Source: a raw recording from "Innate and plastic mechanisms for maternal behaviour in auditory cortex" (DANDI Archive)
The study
Virgin female mice can learn to retrieve isolated pups while co-housed with a mother and litter. The authors imaged calcium in auditory cortex during tones, recorded pup calls and calls morphed in tempo, to ask how much sensitivity to calls is innate and how experience and oxytocin shape it.

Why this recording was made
It is one of many, from several mice and sound sets, and was not chosen for what it shows. This virgin (C57BL/6) had halorhodopsin in oxytocin neurons; during earlier co-housing, slowed calls were played while those neurons were inhibited. Imaging was 24 h after her first retrieval. Prototypical calls (with the most common interval between syllables) were played; the session name lists three, but sound times are not stored. In vivo two-photon imaging of synapsin-driven GCaMP6f in neurons; a cell brightens as calcium rises with firing. One grey panel, no motion or bleaching correction, fixed contrast (gamma 0.7), slight smoothing, enlarged 1.5-fold. The clip is an excerpt (raw frames 128-361 of 1220), 232 frames about 0.26 s apart, 0 to 59.14 s on the clip's clock. A 3-frame running mean (0.8 s) blurs fast changes. Scale not recorded; the view may be rotated or mirrored.

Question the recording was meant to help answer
Do auditory cortex neurons in this mouse change in brightness while prototypical calls are played, and which ones?

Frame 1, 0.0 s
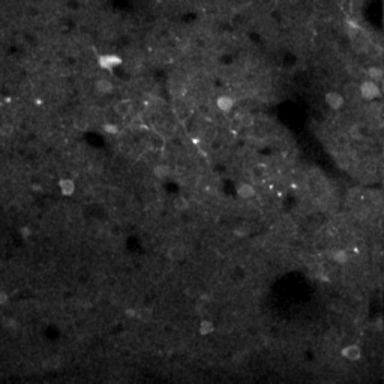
This is a thin optical slice through the auditory cortex of a living mouse, where neurons sit in a felt of axons and dendrites fed by blood vessels. The vessels hold no sensor, so they appear as the dark branching trunk and the large dark round profile; smaller dark spots are probably capillaries or unlabelled cells. When a neuron fires, calcium enters through voltage-gated channels and GCaMP6f brightens within a fraction of a second, then fades as calcium is pumped out. Pup calls reach these cells through the thalamus and local circuits, where excitation and inhibition shape which neurons fire. The recording asks which of them respond to prototypical calls, a day after this virgin first retrieved a pup.

At this moment most somata are dim against a faintly glowing neuropil, consistent with sparse firing. Some cells show a bright rim around a darker nucleus, as expected for a cytosolic sensor; several are filled evenly, perhaps because sensor has entered the nucleus after strong expression. The brightest soma, with short processes, and the bright puncta along thin neurites, probably varicosities or cut dendrites, could be active or simply rich in sensor. One frame cannot separate these; only change over time can.

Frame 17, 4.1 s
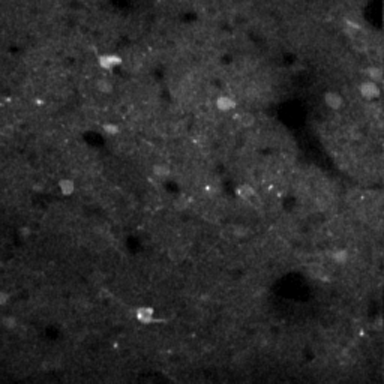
A previously faint neuron fires here, most likely in a short burst. Its ring-shaped soma in the lower field was barely above the neuropil until 3.3 s, then by 4.1 s its cytoplasm and a thin process are bright. Soma and process lighting together fits spikes opening calcium channels across the cell. Nearby vessels and cells stay in place, so a focus shift is unlikely.

Other activity was already ending. Two other ring-shaped somata and the central branching neurites were bright at 0 s and lost more than half their signal within about a second while the tissue held still, as expected when firing stops and calcium is pumped out. A bright punctum on those neurites faded over the same 2 s, so it is probably an active bouton or dendrite segment. Other puncta change with a small tissue shift near 3 s and cannot be read.

The brightest soma and the filled cell beside the vessel trunk hold nearly steady, favouring high sensor levels over bursts. The compact filled soma near the opposite edge instead rises by about half near 1.3 s and returns by 3 s, its rim brighter than its nucleus, so it probably fired weakly. Without sound times, none of this can be called call-driven.

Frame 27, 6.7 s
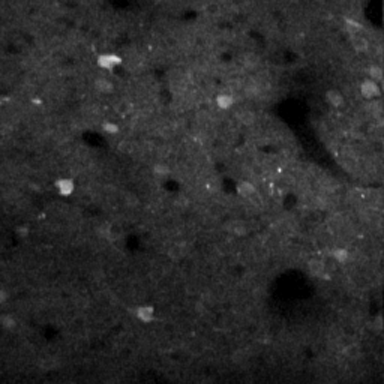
Three neurons are active in sequence, so this is staggered firing rather than one synchronous volley. The cell that lit at 4.1 s stays bright to about 4.9 s, then declines to 6.7 s. Its thin process nearly disappears while the soma still glows, as expected because thin neurites clear calcium faster for their volume. So slow a fade suggests a few further spikes or strong calcium buffering.

At 4.6 to 4.9 s a branching dendritic arbor beside a small dark profile lights along its length, then mostly fades by 5.9 s. Its branches converge on a diffuse glow, probably a soma just out of focus; such widespread calcium fits back-propagating spikes.

The compact filled soma beyond that arbor then brightens, peaking near 5.9 to 6.1 s with a short process visible. This is a much larger rise than its weak one near 1.3 s, and shows that a filled cell can respond. Some late changes in puncta may reflect a slight tissue shift. Call timing remains unknown.

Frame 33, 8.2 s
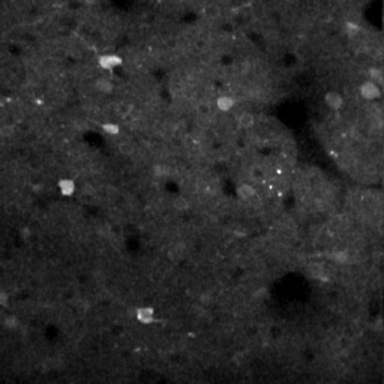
Three neurons brighten together here, while the cortex also settles back from a small shift. The lower ring-shaped neuron, which lit at 4.1 s, falls to about a third of its peak by 7.2 s, then more than doubles by 8.2 s as its side process returns, most likely a second burst. The small filled soma beside the oval capillary, steady until now, rises by about three quarters to a peak near 7.9 s and briefly shows a fine process. The compact filled soma, still bright from its response near 6 s, rises again to about the same time.

Movement (breathing, blood flow or posture) is not enough to explain these rises: the filled soma by the vessel trunk shares the shift yet stays flat. In other mouse cortex, shifts of a few microns change somata about 10 µm wide relatively little, but strongly change boutons under 1 µm (PMC7318612). So the puncta near the trunk that appear or vanish here need not be active, and the thin neurite the brightest soma gains could be either.

The overlap hints at shared drive, from sound or from local circuits, but without sound times it may be chance.

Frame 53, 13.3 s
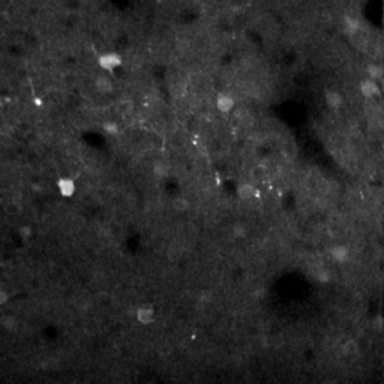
The lower ring-shaped neuron completes its second burst: its soma and processes on opposite sides peak near 9.0 s, slightly above its first response, then fall by half in just under 2 s while nearby vessels and cells stay in focus. The slow fade reflects calcium clearance and sensor kinetics, perhaps with a few late spikes.

From 12.5 s a wider group becomes active. The compact filled soma dims by 10.0 s, then doubles between 12.0 and 13.1 s and shows fine processes. A bright punctum near the tissue edge roughly doubles with it, and winding neurites with several beads light across the centre. These neurites follow the same paths as those fading at 0 s, so they probably belong to one recurring fibre system. The lower ring-shaped soma shows only a small bump.

These rises begin while the tissue is still, so calcium entry most likely started them. At 13.3 s the cortex then moves in depth: capillary profiles and ring-shaped cells blur or vanish. How much of the last brightening is movement cannot be separated. The overlap suggests shared input, but no call time is available.

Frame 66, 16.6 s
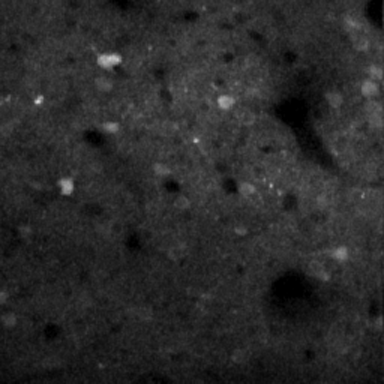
The central neurites complete a calcium transient that outlasts the tissue movement. They strengthen to about 14.6 s, then lose more than half their signal by 15.9 s, although the cortex is back near its earlier depth by 14.3 s. The bright punctum on one of them peaks near 14.8 s and falls by half in about 1.3 s. Rising and fading together while the slice holds fits firing in a fibre system, probably the one active at 0 s. Movement still shapes details: the far end of one neurite fades as the stretch beside its punctum lights, as a section sliding along an oblique process would make it.

The compact filled soma fades steadily from its 13.3 s peak to about half by 15.9 s, its fine processes going first, as expected when calcium is cleared. The lower ring-shaped soma also finishes fading.

One of the two ring-shaped cells that were fading at 0 s brightens to a peak near 14.1 s and halves within a second. It probably fired again, though its rise overlaps the shift. By 16.4 s another small movement dims the puncta. No response can be tied to a call.

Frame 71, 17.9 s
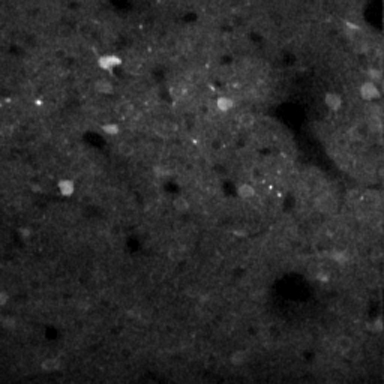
The cortex is still shifting through the focal plane, and no neuron gives a clear new burst. Most of the change comes by 17.4 s, and structures that share no activity change together: the vessel trunk, which holds no sensor, sharpens and shows a fine side branch, while faint ring-shaped somata emerge to its left and the brightest soma regains a short process. A similar change came at 8.2 s, so the slice is probably returning to about that depth.

The filled soma right of the trunk and the puncta beside a small dark profile brighten over the same period. Sharper focus is the simplest cause, though a little calcium entry at those varicosities cannot be excluded.

The soma above the large round vessel instead dims and blurs, and its thin process weakens. Loss of focus fits the blur, but calcium clearance after firing could contribute. Neither direction of change can be read as a call response.

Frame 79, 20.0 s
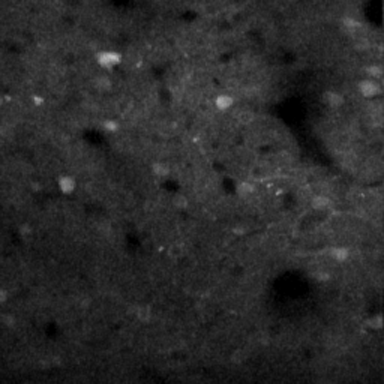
A branching set of neurites right of centre most likely filled with calcium here. From 18.4 to 18.7 s several stretches light together: a thin process beside the bright puncta, another by the lower end of the vessel trunk, and curved branches above the large round vessel. They peak at about 19.2 s while vessels and somata stay sharp, which argues against refocusing. Such a joint rise fits back-propagating spikes in one neuron's dendrites, though a branching axon is possible.

The branches have lost about a quarter of their signal by 19.5 s, before the tissue moves, as expected when thin processes clear calcium quickly. From 19.7 s the tissue shifts and blurs, so the rest of the fade mixes clearance with lost focus. A soma emerges among the branches by 20.0 s, possibly their parent cell just outside the earlier plane. The soma above the round vessel also brightens and regains its process, but only during this shift, so its firing is uncertain. Without sound times, the arbor's response cannot be assigned to a call.

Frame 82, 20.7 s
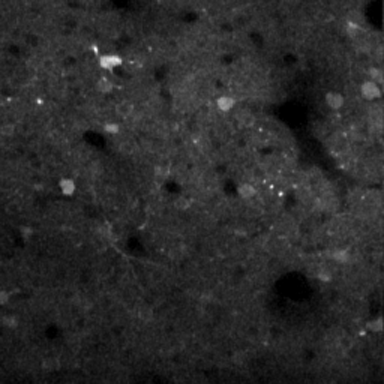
The cortex returns through the focal plane, and as it settles a dendritic arbor beside the small dark profile lights up, its signal rising more than threefold from 20.2 to 20.7 s. Its branches follow the same paths as the arbor seen at 4.6 to 4.9 s and again meet at a diffuse glow, so this is probably the same neuron firing a second time, with spikes spreading calcium through its dendrites. The refocusing that accompanies the rise could exaggerate it.

A stout bulb beside the brightest soma and a short beaded neurite near it also brighten abruptly by 20.7 s. They could be sensor-rich branches entering the section or neurites filling with calcium; the soma itself returns only to its usual level.

Most other change is movement. Vessel profiles that hold no sensor gain crisper edges together with several filled somata, and the puncta beside the small dark profile near the trunk tighten from streaks into points. The arbor right of centre and the soma among its branches are lost during this shift, so that soma remains an unconfirmed parent. The soma above the round vessel also blurs and dims.

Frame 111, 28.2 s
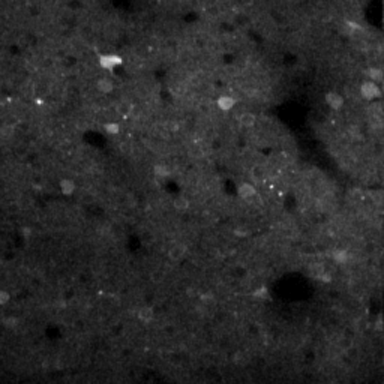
Several neurons fire in turn while the tissue is mostly still. The dendritic arbor near the capillary peaks at about 21.0 to 21.2 s and falls by half by 22.0 s, completing its second transient. The bulb beside the brightest soma peaks near 21.2 to 21.5 s and fades over about two seconds. The soma barely changes, so the bulb may belong to another cell's neurite.

A single punctum beside the small filled soma rises from 22.3 s, peaks near 24.8 s and halves in about 2 s. A spot that brightens alone fits local calcium in a bouton or a cut process.

The lower ring-shaped neuron then fires a third burst. Its soma starts upward near 24 s and peaks at about 24.8 s, with a long process on one side and a short one on the other; the long process is lost by 25.6 s while the soma fades until 28.2 s. It is the cell that lit at 4.1 and 9.0 s, and this smaller response halves in 1 s rather than 2, as fewer spikes would allow.

A soma beside the large round vessel brightens with a process from 27.9 s, before any shift, so it is probably firing. Repetition alone does not establish call tuning.

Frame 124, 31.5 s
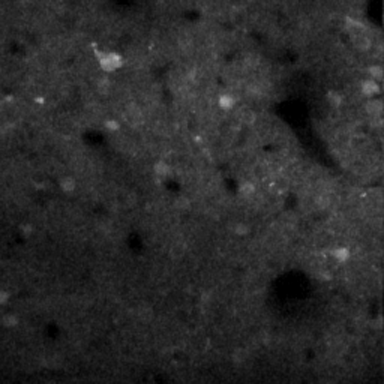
The soma beside the large round vessel completes a brief transient, then the cortex moves in depth. That soma peaks near 28.4 to 28.7 s and loses about half its rise by 29.7 s while the tissue is steady, as expected after a short burst; the later shift hides the end of its decay. Most other somata hold steady to 29.7 s.

Movement starts by about 30.2 s, and the largest displacement comes between 31.0 and 31.5 s. The brightest soma dims abruptly while its process, ending in a small bulb, comes into view, and the filled soma left of the vessel trunk blurs as the puncta beside the small dark profile fade. Calcium clearance should not reveal a process as its soma darkens, so a changed slice fits better.

The soma above the round vessel brightens and gains its process in this same shift, as at 20.0 s. That repeat weakens the case for firing then: its brightness probably follows depth. The lower ring-shaped neuron disappears without a visible further burst, though loss of focus could now hide one.

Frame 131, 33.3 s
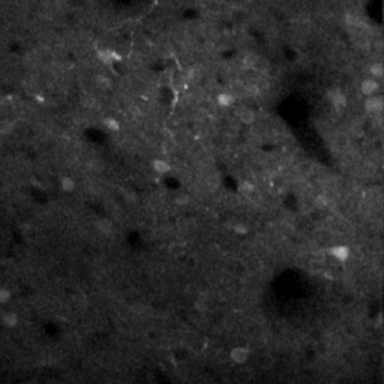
A winding, beaded neurite beside a dark profile left of centre is the main candidate for activity, but movement in depth confounds it. The profile, which holds no sensor, is distinct by 31.7 s; the neurite first shows at 32.8 s and strengthens steadily to 33.3 s, with stretches above and below joining in. A branched neurite at the upper edge starts about a quarter of a second later. The delay and the smooth rise favour calcium entering axons or dendrites. However, the cortex shifts again over the same half second, filled somata sharpen and the brightest soma changes shape by 33.3 s, so a tilted slice may simply be reaching these processes.

A ring-shaped soma near the lower edge emerges at 31.7 s with short neurites nearby, is clearest at about 32.0 to 32.3 s, then dims to about half by 33.3 s. It may have fired briefly, though its appearance coincides with refocusing.

The soma above the round vessel regains a compact, bright body and process only at 33.3 s, again during a shift. None of these changes can be tied to a call.

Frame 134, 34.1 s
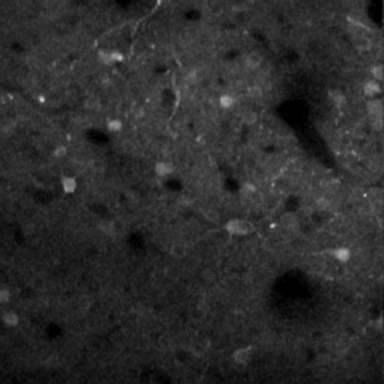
The compact filled soma fires again as the cortex slides to a new depth between 33.8 and 34.1 s. It nearly doubles in that quarter second and regains fine processes. It was dim when the slice shifted by a similar amount near 32 s, so depth alone is unlikely to explain the rise.

An oval neuron above and left of the large round vessel is a second candidate. It is a small blob at 33.3 s, elongates by 33.8 s, then shows a bright rim around its nucleus and several long processes. Calcium entering soma and dendrites together would fit spikes, but its growing outline suggests the slice is also moving toward its middle.

Unrelated structures change with the shift: puncta sharpen around the lower vessel trunk, and the ring-shaped soma near the lower edge loses its round outline. The branched neurite at the upper edge is strongest near 33.5 to 33.8 s. The winding neurite left of centre peaks at 33.3 to 33.5 s and has lost about a third of its signal by 34.1 s, which could be the start of calcium clearance or a changing slice.

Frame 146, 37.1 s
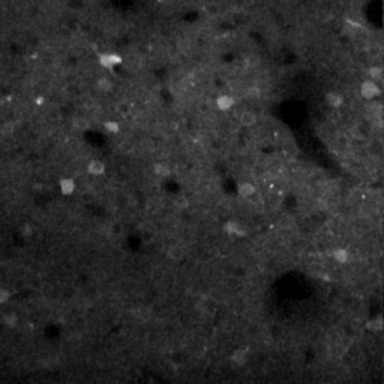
Three neurons respond within about a second, the closest grouping in several seconds. The oval neuron above and left of the large round vessel brightens strongly by 34.6 s, peaks near 34.8 s and shows several radiating dendrites. The compact filled soma, already rising, peaks at 34.6 s and falls by about a third by 35.8 s. Near the lower edge, a branched neurite beside the ring-shaped soma peaks near 35.1 s and is nearly gone by 36.1 s. Between 34.6 and 35.8 s vessels and nearby somata hold fairly steady, and the oval cell's dendrites fade before its soma, as expected if thin processes clear calcium faster. The overlap suggests shared drive, though it could be coincidence.

The winding neurite left of centre and the upper-edge branches fade smoothly together and are gone by about 35.6 s. They do not return near 36.4 s, when the cortex is displaced by a similar amount and the soma above the round vessel brightens again. That makes a calcium transient likelier than movement alone, but the slices are not identical.

A ring-shaped neuron beside the compact soma, barely visible earlier, brightens around its nucleus by 37.1 s. It may be firing, but the tissue is still settling.

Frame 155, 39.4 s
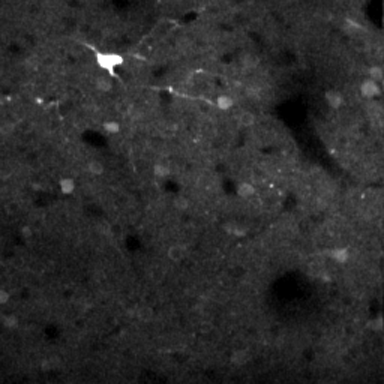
The brightest soma fires a strong, probably sustained train of spikes, the largest response so far. It brightens by 38.4 s and reaches the display ceiling by about 38.9 s, so its true peak is hidden. Its stubby processes extend into long dendrites. From 38.4 s, separate beaded stretches also light, near the upper capillaries, toward the filled soma left of the vessel trunk and beside the leftmost puncta, and they climb steadily to 39.4 s. Vessels and neighbouring somata stay in place, so refocusing cannot explain this. These stretches are probably its dendrites or axon crossing the slice, though the links lie out of plane. Beaded neurites hint at an interneuron, but that is a guess. The cell is therefore excitable as well as rich in sensor.

The ring-shaped neuron beside the compact filled soma peaks near 37.4 s and falls by about half within the next second while the small filled soma nearby stays level, favouring a brief calcium transient. The compact soma itself brightens by about half to 38.1 s and then dims; the tissue was settling as it rose, so a weak response is only probable. Without sound times, no response can be assigned to a call.

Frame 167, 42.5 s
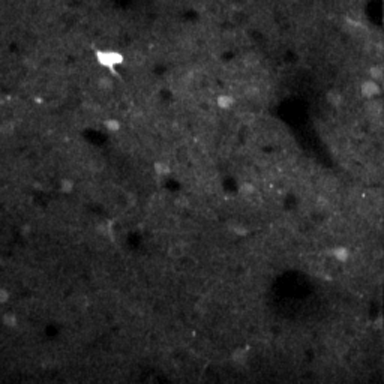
The brightest neuron is clearing calcium from its thin branches while its soma stays loaded. The beaded stretches peak at about 39.9 s, halve within 0.8 s and are nearly gone by 41.5 s, while vessels and nearby somata hold largely steady. Thin processes clear calcium faster for their volume, and their shared rise and fall strengthens the case that they belong to this cell. Most of the soma stays at the display ceiling to 42.5 s, but its unclipped margin and process bases already fall by about a quarter by 41.5 s. So calcium there is declining slowly, while the core's time course stays hidden.

Near the lower edge, the ring-shaped soma and branched neurite that lit near 35.1 s respond again. A bright punctum appears by 39.9 s, then soma and branches rise from 41.0 s, peak near 41.7 s and fade. The branches match the earlier pattern closely and rise before the slice moves, so spiking is probable; the punctum may belong to another cell.

A short part of the arbor by the left-central capillary appears as the slice shifts from 42.0 s, so it need not be active. The compact filled soma dims gradually, probably clearing calcium.

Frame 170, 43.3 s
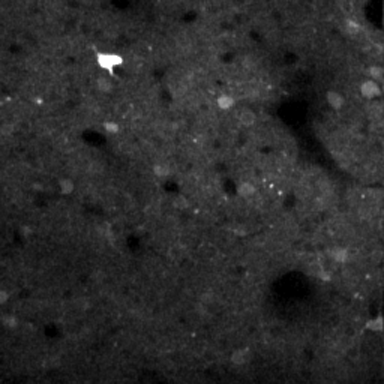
The cortex is sliding back toward a depth sampled earlier, and this accounts for most of the change. From 42.8 s the vessel trunk sharpens toward its side branch, the puncta beside the small dark profile tighten into points and the filled soma right of the trunk becomes distinct, while the soma above the large round vessel blurs and dims. The same combination appeared near 17.4 s, so those opposite changes probably follow depth, which further weakens the case for calcium entry at the puncta then.

The best candidate for firing is a soma at the tissue edge beyond the round vessel, below a dark profile: barely visible at 42.5 s, it is bright with a process by 43.3 s. A thin neurite near the filled soma left of the trunk also appears by 42.8 s and weakens by 43.3 s. Either could be a calcium transient or a structure crossing the slice.

The brightest soma remains at the display ceiling, so its calcium is still high; its lower process shortens through clearance, lost focus or both.

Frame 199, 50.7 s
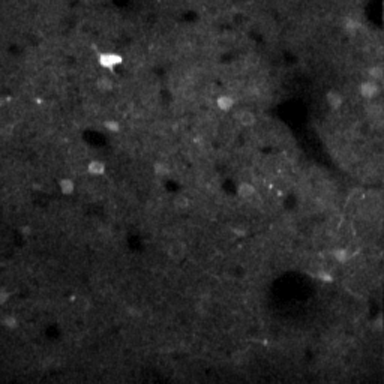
Two neighbouring neurons that fired before fire again in succession. The lower is the compact filled soma: nearly dark at 45.3 s, it peaks at about 47.4 s with a thin dendrite, then halves in 2 s as calcium is cleared, the dendrite fading first. The upper is the ring-shaped neuron seen near 37.4 s: it rises from 49.4 s, peaks at about 50.4 s at roughly twice its earlier height, and is already falling by 50.7 s. The adjacent capillary and somata barely change, so refocusing is unlikely. Staggered onsets argue against one synchronous volley, though both could follow different calls.

The central punctum and a thread of neurite beside it light briefly near 49 s with the tissue still, as at 14.8 s, so this fibre is probably active again.

By 50.7 s neurites below the vessel trunk light with a soma at the rim of the large round vessel. Their paths do not match the arbor seen near 19 s, so this is probably another cell; a slight shift may add to it.

The part of the brightest soma at the display ceiling has shrunk to about a quarter of its area at 40.5 s, so its calcium has been falling for most of the past ten seconds, slowly enough to suggest continued firing or strong buffering.

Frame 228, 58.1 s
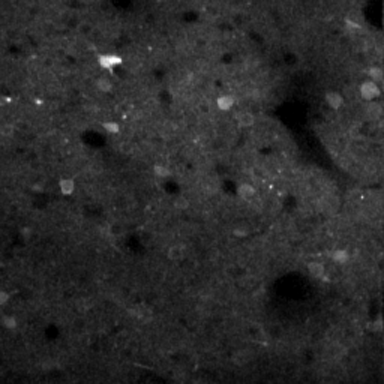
A long beaded fibre lights across the upper tissue, separate from the brightest neuron. From 51.7 s thin stretches running past the small filled soma toward the leftmost punctum brighten together, peak near 53.3 s and are gone by about 55 s, while vessels stay put. The punctum on this line brightens about fourfold and takes over 3 s to halve, longer than the thin fibre. An axon with a large varicosity would fit. The paths differ from the branches lit near 39.9 s and the brightest soma shows no rise, so that cell probably did not fire again.

The lower ring-shaped neuron, active at 4.1, 9.0 and 24.8 s, gives its weakest clear burst, rising from 52.5 s to about 53.8 s. Its overlap with the fibre could be shared drive or chance. The punctum beside the small filled soma then peaks near 56 s, exactly where one did near 24.8 s.

The upper neighbour fades almost completely by 53.8 s. The compact filled soma dims to 56.8 s, then more than doubles by 58.1 s, its rim brighter than its nucleus and a thin dendrite showing, probably another small burst.

The neurites below the vessel trunk fade by 52.0 s, supporting a transient. A ring-shaped soma then emerges above the round vessel as its neighbour dims, probably a depth shift.

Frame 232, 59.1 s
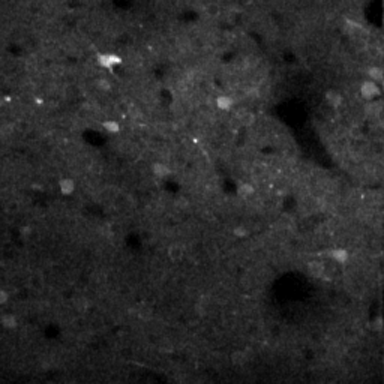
The central punctum brightens again as the clip ends, and calcium entry is a fair explanation. It is faint through 58.9 s, then roughly doubles at 59.1 s with the same thin neurite beside it that was active near 0, 14.8 and 49 s. A small depth shift comes at the same moment: the puncta beside the small dark profile dim, the vessel trunk's side branch blurs and the soma above the round vessel regains its process. The decay that would settle it lies beyond the clip.

The compact filled soma keeps almost all the brightness it gained by 58.1 s, so that rise was not a passing focus change. Its rim falls slightly while its centre rises, evening out the ring. Calcium spreading into a sensor-filled nucleus would do this, as would slight movement.

The small filled soma beside the oval capillary rises to about a quarter above its usual level by 58.9 s, a possible weak response like its larger one near 8 s.

Overall, a few neurons fire sparsely, several of them repeatedly, while most somata change little. Without sound times, none can be called call-responsive.

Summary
This slice of auditory cortex fires sparsely, and much of the activity comes from a few cells that respond again and again. Spikes open calcium channels, GCaMP6f brightens, and the signal fades as calcium is cleared, usually from thin processes before somata. One lower ring-shaped neuron fires near 4.6, 9.0, 24.8 and 53.8 s. One compact filled soma peaks near 6, 7.9, 13.3, 34.6 and 47.4 s, with smaller rises between. A ring-shaped neighbour fires near 37.4 and 50.4 s, a dendritic arbor near 4.9 and 21.2 s, and a lower-edge cell near 35.1 and 41.7 s. An oval neuron fires once, near 34.8 s. Central neurites are active near 0 and 14.6 s and probably at 49 s.

The largest response belongs to the brightest neuron. From 38.4 s it drives its soma to the display ceiling and fills beaded branches, which are nearly clear by 41.5 s. The soma falls slowly and by 59.1 s looks much as it did at 0 s. A different beaded fibre lights near 53.3 s. The brain also moves in depth repeatedly, making small neurites and some cells appear or vanish without firing.

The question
Partly. Some neurons clearly change in brightness, but the movie cannot show that pup calls caused it. The strongest evidence is the brightest neuron at 38.4 to 39.9 s, the lower ring-shaped neuron's four bursts, the compact filled soma, its ring-shaped neighbour at 50.4 s and the oval neuron at 34.8 s. Nearby vessels and somata held fairly steady during most of these rises. The soma above the round vessel mostly follows depth. In two other recordings of the same field, with other call sets, the compact soma and the brightest neuron also give large changes, so their activity is not confined to this set. Without sound times, call-driven and spontaneous firing look alike, and tuning or effects of experience cannot be judged.

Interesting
The brightest neuron's soma takes more than 10 s to come down while its branches clear in about 2 s. This could mean prolonged firing, strong buffering or sensor overload, and its beaded branches hint at an interneuron. In another recording of this field it also decays over tens of seconds, so slowness may belong to the cell. Clipping hides the core's time course; cause and identity are guesses. Unclipped raw data, targeted electrical recording and interneuron markers would test them.

Activity sometimes clusters: three cells rise together near 8 s, a group starts near 13 s and three overlap near 34.8 s. This could reflect a shared sound or shared local drive. I see no regular period: the lower ring-shaped neuron's intervals are about 4, 16 and 29 s, and total activity does not repeat at any fixed interval I could detect. Aligning motion-corrected traces to sound times, against shuffled times and silence, would test it.

Most evenly filled somata change little, yet the compact filled soma is among the most active cells. In its early rises its rim can outshine its nucleus, and the two even out later, as if calcium reaches a sensor-filled nucleus with delay. In mouse somatosensory cortex, nucleus-filled GCaMP6m neurons were less responsive (PMC9699699), so filling may matter for the quiet ones, or they may simply fire rarely. Confidence is low. Comparing nuclear filling with response size across cells and weeks, beside a nucleus-excluded sensor, would help.

